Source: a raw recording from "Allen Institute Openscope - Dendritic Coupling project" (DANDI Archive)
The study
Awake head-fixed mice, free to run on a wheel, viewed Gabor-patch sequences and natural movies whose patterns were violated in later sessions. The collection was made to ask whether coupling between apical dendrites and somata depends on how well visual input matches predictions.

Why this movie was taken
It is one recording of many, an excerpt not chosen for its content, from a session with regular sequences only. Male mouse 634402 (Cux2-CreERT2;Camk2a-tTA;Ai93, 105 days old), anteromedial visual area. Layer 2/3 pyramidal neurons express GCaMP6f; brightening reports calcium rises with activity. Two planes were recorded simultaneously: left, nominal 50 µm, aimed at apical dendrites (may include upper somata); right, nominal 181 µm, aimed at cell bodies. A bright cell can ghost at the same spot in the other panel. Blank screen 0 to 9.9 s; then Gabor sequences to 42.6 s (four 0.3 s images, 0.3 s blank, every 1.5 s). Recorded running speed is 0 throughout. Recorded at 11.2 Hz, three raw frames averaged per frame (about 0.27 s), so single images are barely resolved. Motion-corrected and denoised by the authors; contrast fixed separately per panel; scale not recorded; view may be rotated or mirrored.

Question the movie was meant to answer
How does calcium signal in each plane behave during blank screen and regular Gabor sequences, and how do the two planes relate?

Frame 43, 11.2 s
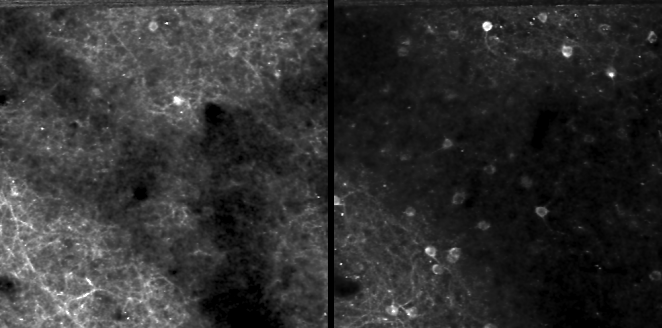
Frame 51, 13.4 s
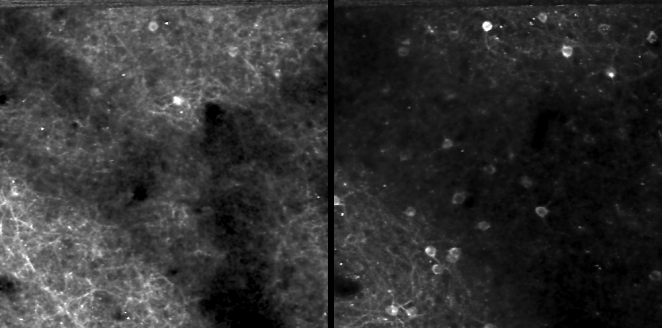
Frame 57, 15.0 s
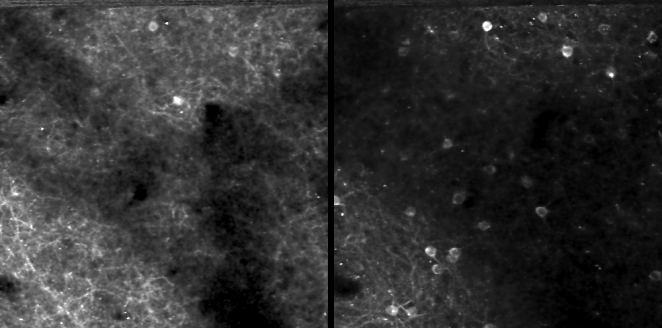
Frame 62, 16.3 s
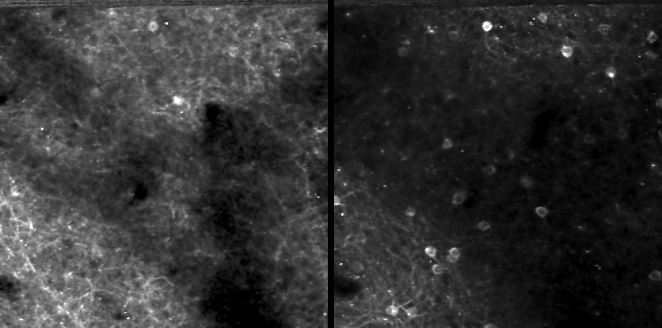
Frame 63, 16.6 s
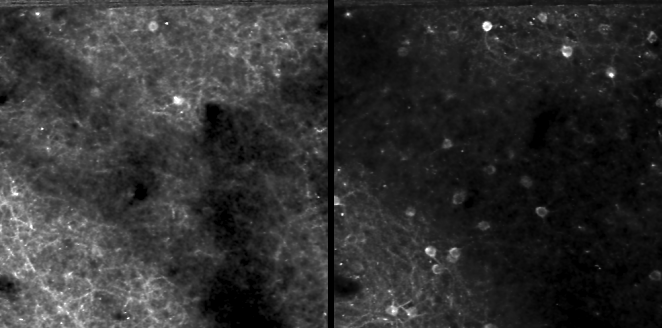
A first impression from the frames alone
One dendritic branch is active late in every second Gabor sequence for four repeats. The notes call this branch unreliable because they test it only against sequence onset. Its reported activity times are 11.2 s (end of the first long event), 14.2 s (one arm), 17.1 s and 20.1 to 20.3 s. These are about 3.0 s apart, or two sequence periods, and all fall about 1.2 to 1.4 s after the preceding scheduled onset, when the fourth image ends or the blank begins. Inference: the branch may prefer the last image of particular sequences, respond to image offset, or anticipate the next sequence; the last would matter for a prediction study. The first event began at about 10.2 s, so its 11.2 s phase is only the tail of a longer response, and the pattern was found after the fact. The lapse after 20.3 s could be adaptation, a different sequence identity, or chance.

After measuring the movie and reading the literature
Dendrite brightens late in a few visual sequences
After the pattern sequences began, one thin branched nerve-cell process in a mouse's visual cortex lit up a few more times, late in 4 of the next 20 or so sequences, but the apparent every-second-sequence rhythm rests on too few events to count as a real pattern.

The decisive tests, with raw 11.2 Hz traces, sequence orientation and the whole session, could not be run. The tests that could be run do not support the every-second-sequence claim.

What is seen: a Y-shaped superficial process brightens strongly just after the Gabor block begins and later at 14.2, 17.1, 20.1-20.3 and 27.6 s. It is not motion or crosstalk. All 4 of these later peaks lie 1.17-1.44 s after a scheduled onset. With true peak times this gives p = 0.02, uncorrected; my earlier 0.004 used an averaged time for the third peak. Adding the largest event, at 10.44 s, gives 0.26, and amplitude-weighted shuffling gives 0.29. Other periods, for example 1.03 s, fit as well, and timing uncertainty alone can move p to 0.10. The pattern was chosen after the fact.

The 11.2 s member of the proposed series is the end of the opening burst, so "four repeats" is three events plus a tail. The next event comes five sequences later and then there is silence for 15 s.

Could processing make it? The movie is denoised and three-frame averaged. Large events are flanked by ramps and plateaus of about 10 displayed frames, which probably explains the slow rise before stimulus onset. An echo at 11 frames is absent around other large events, and arms differ between events: upper 119, lower 20 units at 14.2 s; 82 and 131 at 17.1 s. The events themselves are unlikely to be made by processing, but their exact phase is blurred, and a 42.6 s excerpt limits counts.

The same field was found in two later sessions, and the branch series in 0 of 2; the process may be out of plane. Next day, 3 of 8 other units locked near 1.0 s, more than at wrong periods; the other movies give mixed or null counts. I infer intermittent drive by a late image as slightly likelier than chance. Cause is untested. Anticipation is not excluded: the 20.3 s event is still raised after the next onset, though two others have dropped.

A deep-panel patch correlates at 0.61 but only through one shared event, within a shift null.

The record does not report this, and I found no paper for the dandiset. The nearest paper opened, PMC10849505, already shows late-sequence and gray-period peaks and ramps in layer 2/3 V1 somata at baseline. What is left is one AM branch and a single clear one-arm event, of a kind known though rare in layer 5.

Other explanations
Chance alignment of spontaneous or state-linked events, chosen after the fact: about 42%. FOR: the negative tests above, 15 s of silence after 27.8 s, no repeat at the site. AGAINST: 4 of 4 later peaks in the same third of the cycle.
Offset or blank response: about 7%. Rises often start before 1.2 s (17.1 s event up at phase 0.96, 27.6 s event at 0.90), but frame timing is uncertain by about 0.13 s.
Anticipation of the next sequence: about 3%. Two events (17.1, 27.6 s) have dropped by the next onset. The 20.3 s event has not: it climbs from about phase 0.9 and is still raised 0.2 s after the next onset, so this rival is not excluded. Regular-only data cannot separate it from sensory timing.
Processing artefact as source of the spacing: about 3%. Ramps and plateaus about 10 displayed frames long flank big events, and the spacing is 11 frames. But event-triggered averages over other large events show no bump at +/-11 frames (0.00 to -0.02) and arm patterns differ between events.
Motion, crosstalk: less than 1%. Shifts at most 0.1 px; no correlated deep structure at the same spot.
Deep-panel partner: one small patch elsewhere (about x 269, y 28 in the right panel) correlates at 0.61 for t >= 12 s. It shares clearly only the 20.1-20.3 s event (13 sd), and the maximum r of 0.61 is within the circular-shift null (median 0.56, 95% 0.65): not evidence of a partner.

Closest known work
Nearest: PMC10849505 (opened in passages): layer 2/3 V1 under an ABCD-gray sequence; subsets of cells peak about 300 ms after gray onset or ramp before the next sequence, already at baseline. Same: activity late in a repeated sequence. Differs: V1 somata, many trials. Left as new here: only one AM branch with 4 later events, not an established effect.
PMC10860604 (opened in passages): same Gabor design and layer 2/3 distal apical dendrites; V1, population averages.
PMC10192216 (opened in passages): data paper; mean orientation random per sequence.
PMC13496207 (opened in passages): ramping reflects intrinsic timing rather than prediction; secondary peak about 250 ms after offset.
PMC6974354 (opened in passages): V1 layer 5 tuft branch-specific transients under 3%, mostly small; same kind as the one-arm event, other layer.
PMC6821494 (opened in passages): motor cortex, mostly global events with branch compartments.

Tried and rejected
Motion and background change: rejected. Crosstalk: rejected. Deep partner: best patch not above a circular-shift null. Echo at the 3 s spacing: none in other large events; the high-pass filter used there would hide slow plateaus but not a bump. Phase scan of all active sites with six wrong periods: locked at p < 0.05 and 1.5 s in 2 of 15, 3 of 8, 5 of 30, 1 of 40 and 0 of 11 units across the five movies. Tests that could not be run: raw frame rate, orientation labels, whole session. A check failed on a library argument and a check gave no output; both were redone. The denoising method was not found in print, so its window is inferred from the pixels.

